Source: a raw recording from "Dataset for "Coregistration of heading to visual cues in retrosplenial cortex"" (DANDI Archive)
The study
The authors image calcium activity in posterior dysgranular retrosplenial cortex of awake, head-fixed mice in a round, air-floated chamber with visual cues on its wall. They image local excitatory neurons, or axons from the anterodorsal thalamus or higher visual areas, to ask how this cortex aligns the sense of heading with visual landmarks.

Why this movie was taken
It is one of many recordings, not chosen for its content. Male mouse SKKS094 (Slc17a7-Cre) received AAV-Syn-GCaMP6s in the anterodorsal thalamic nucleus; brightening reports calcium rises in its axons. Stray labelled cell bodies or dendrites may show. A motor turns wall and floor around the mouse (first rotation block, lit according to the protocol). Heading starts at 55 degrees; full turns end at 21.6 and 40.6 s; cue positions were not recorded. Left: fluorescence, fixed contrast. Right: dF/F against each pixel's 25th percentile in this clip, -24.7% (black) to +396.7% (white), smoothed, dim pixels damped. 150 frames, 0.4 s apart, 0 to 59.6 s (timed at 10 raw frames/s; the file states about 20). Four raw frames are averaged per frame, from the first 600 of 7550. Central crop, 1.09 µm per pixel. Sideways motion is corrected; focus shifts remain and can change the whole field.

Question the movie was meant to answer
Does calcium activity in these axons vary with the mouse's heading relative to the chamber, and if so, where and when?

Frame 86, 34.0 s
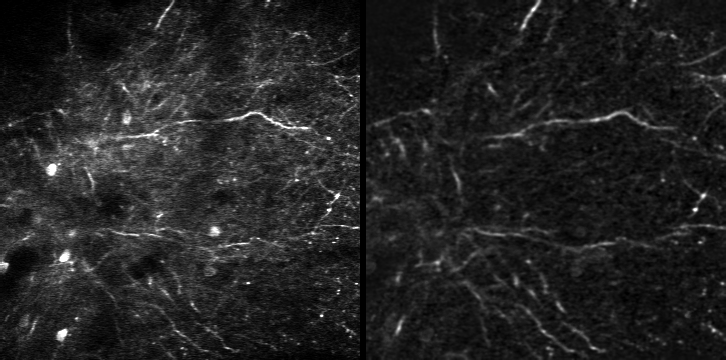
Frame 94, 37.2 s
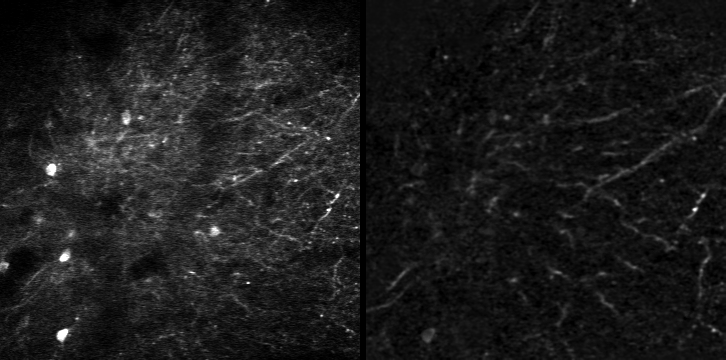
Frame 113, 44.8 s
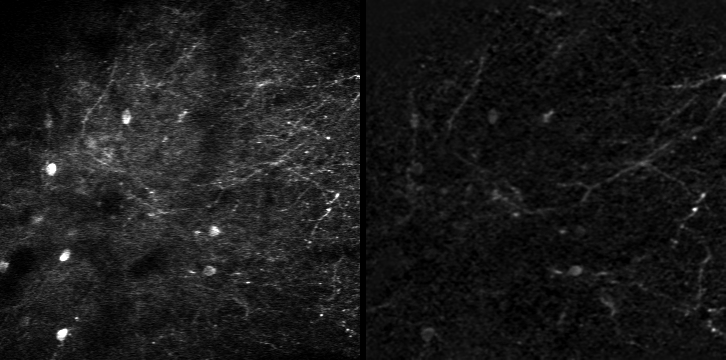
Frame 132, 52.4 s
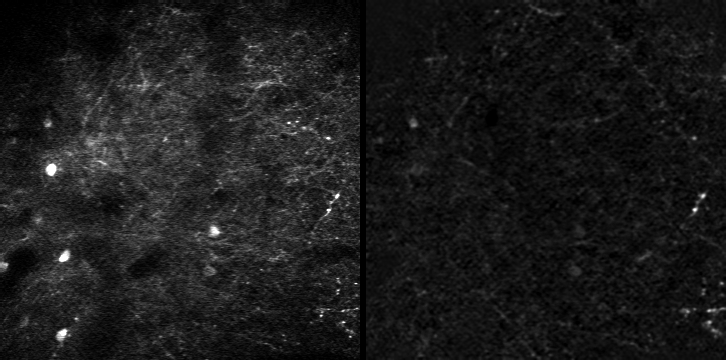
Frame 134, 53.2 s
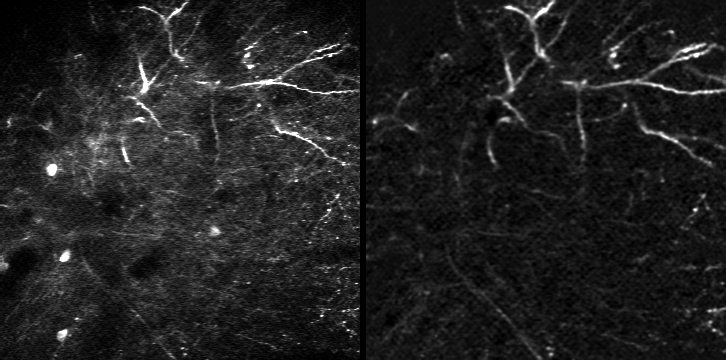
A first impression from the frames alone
A beaded, axon-like set on the right appears in similar form about one turn apart, a recurrence the notes missed. Seen: at 32.0 s, and partly through 35.6 s, three separate elements are bright together: a short top segment, a beaded fork at the right margin, and a varicose fibre joined by a thin curved branch. The top segment and fork are absent in the sampled frames from 37.2 to 47.6 s; another segment occupies the fork's region at 44-45.6 s. Much the same three-part pattern returns at 49.2-50.8 s and is largely gone at 52.4 s. If the chamber turned steadily, 32.0 and 50.8 s are at nearly the same heading. Inference: these elements look more axonal than the smooth diagonals on which the summary rests, so they may be a better candidate for heading-linked thalamic input. Against this, the overlap is partial (35.6 s is well past the second episode's headings), nothing similar is seen one turn before 32 s when the plane differed, and oscillating focus could restore the same layer.

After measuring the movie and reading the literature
Nerve fibres flash twice, only loosely matching direction
In one mouse's brain a few fibres lit up together twice, about one chamber turn apart and with no sign of a focus change, but the two flashes came at largely different directions, and two flashes cannot show that the fibres signal direction.

The test that would decide this, many turns of the same fibres against shifted controls, cannot be run on the 600-frame excerpt, and the tests that could be run did not support heading tuning.

What is seen is real but smaller than described. Two processes at the right edge, a short top segment and a curved branch, brighten together at 32 s and again at 49-51 s, with the fork following more weakly. Of 26 structures bright in the first bout, 4 return at more than 40% of their amplitude, and all 4 belong to the named set. The top segment goes from 14 to 104 and later to 82. Focus is an unlikely cause: 1,039 stable pixels keep their pattern and gain through both bouts with no step, and the top segment is uncorrelated with that index (0.11). Absence near 13 s means nothing, because the plane was different then. Averaging four frames or the display scaling could not produce bouts this long.

Several measurements go against the reader's wording. The beaded fibre is just as bright near 43 s, at about 98 degrees, when the curved branch is dark and a different branch is lit. The fork brightens at other times, and its second bout is within its own variability. Fork and bead patterns already match the first bout before the second begins. Calibre does not favour axons: the curve is 2.7 um wide, the smooth diagonals 1.6-2.2. Dendrite-like processes are evident in this mouse's next recording. Cell identity is untested.

The headings differ. The top segment is above half-maximum at 254-330 degrees, then at 219-248, and the second peak of the first bout has no partner a turn later. Profiles of the two turns correlate at 0.16, ordinary among circular shifts (p=0.29). Two onsets this close arise by chance about one time in six, before post hoc choice (inference).

Support from other fibres is lacking. Seven of 53 units recur one turn later within 35 degrees, against 9.9 expected by shuffling, although that detector missed the second bout of the top segment. A lag test shows no recurrence once the set is removed; with injected signals it detects tuning in a fifth of units but not a tenth. Earlier, cruder tests had hinted at an excess in this movie. None of the 5 other movies shows the set, though none is a fair control.

The source paper already reports single-peaked heading tuning of these thalamic axons (Fig. 4D caption), tested over many turns. Nothing beyond it is demonstrated here: two in-focus co-activations of a few processes, cause unknown.

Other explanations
1. Focus oscillation (about 5%). For: large plane drift in the first 20 s; no second colour channel. Against: no step in stable-structure correlation or gain at either onset, and top uncorrelated with the index (0.11). The top rises within about 0.8 s and the first bout decays over seconds. A small tilt confined to this corner is not excluded.
2. Local dendrites rather than thalamic axons (identity question, about 45%; separate from timing). For: labelled cell bodies; branching smooth processes at 53 s; a radiating star of thick processes at frame 81 of rec_16005699. Calibre gives no support for 'more axonal': curve FWHM 2.7 um, top 1.6, smooth diagonals 1.6-2.2. Against: the beaded look. Untested: no second marker.
3. Arousal or movement-linked activity (about 25%, part of the 67%). For: other fibres brighten in bout 1. Against: only 7 of 72 units rise steeply at bout 1 by one criterion and 11 of 72 by another, so not field-wide; 2 units share onsets in both bouts. Behaviour was not available.
4. Heading tuning with a roughly 30 deg slip of the compass (about 10%, part of the 28%). For: best shifts 33-42 deg for four traces. Against: those traces were chosen for co-activity, so this is one event pair, not four; once the set is removed no unit-level recurrence remains at any lag from 180 to 510 deg (largest z 0.5, at 345 deg).

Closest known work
Nearest: PMC10082791 (opened), the source. Same region and assay; ADN axons unimodally tuned over many turns. Left as new here: nothing demonstrated.
PMC10932540 (opened, passages): tetrodes in freely moving mice; preferred directions of ADN HD cells stable (r=0.93). Differs: spikes, no axons.
PMC9770022 (opened, passages): rat ADN HD cells under rotation, including head-fixed; landmarks spared preferred directions, in the dark they drifted more readily. Differs: the animal turned.
PMC10060160 (opened, passages): calcium imaging of thalamic HD cells during drift and reorientation. Differs: no axons in RSC.
PMC7318612 (opened, passages): micron-scale z-motion changes bouton brightness. Same artefact concern.
PMC12121936 (opened, passages): z-artefact removal and grouping of axon ROIs. Method only.
PMC10504749 (opened, passages): AAV1 can label postsynaptic neurons, one possible source of stray dendrites; serotype here unknown to me.

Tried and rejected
Whole-field similarity by lag: main peaks near one turn (0.034 vs -0.013 flank) but other movies peak at unrelated lags. Tile-onset pairs: excess near one turn in main (0.286 vs 0.175), 16005694 and 16005695, and in 16005685 on only 9 pairs; reversed in 16005699 and 16005689; neighbouring tiles not independent. Clustered units including the set: p=0.03 at zero shift, maximum at -15 deg; this positive result did not survive removing the set and using a rolling baseline.
Sensitivity of that lag test: z at 360 deg is -0.5 with no injection, 1.0 with 10% of units given added tuned signals, 3.1 with 20%, 8.5 with 50%. It would therefore detect strong tuning in a fifth of units but not in a tenth. Injected signals equalled each unit's own peak and had no slip, so weaker or slipping tuning could be missed.
The onset-count test (7 of 53 vs 9.9 expected) is less sensitive: its detector found only the first bout of the unit containing the top segment and missed the second, and did not flag either bout in the other set units. It argues weakly.
Search for the same fibres in rec_16005699 failed.
Data handling: the four-frame average (0.4 s) cannot create a two-bout pattern lasting 1.6-4 s, and I used the fluorescence panel, not the percentile-scaled dF/F panel. The 600-frame excerpt does limit the finding to two in-plane turns and is the main reason it looks like a recurrence of interest.

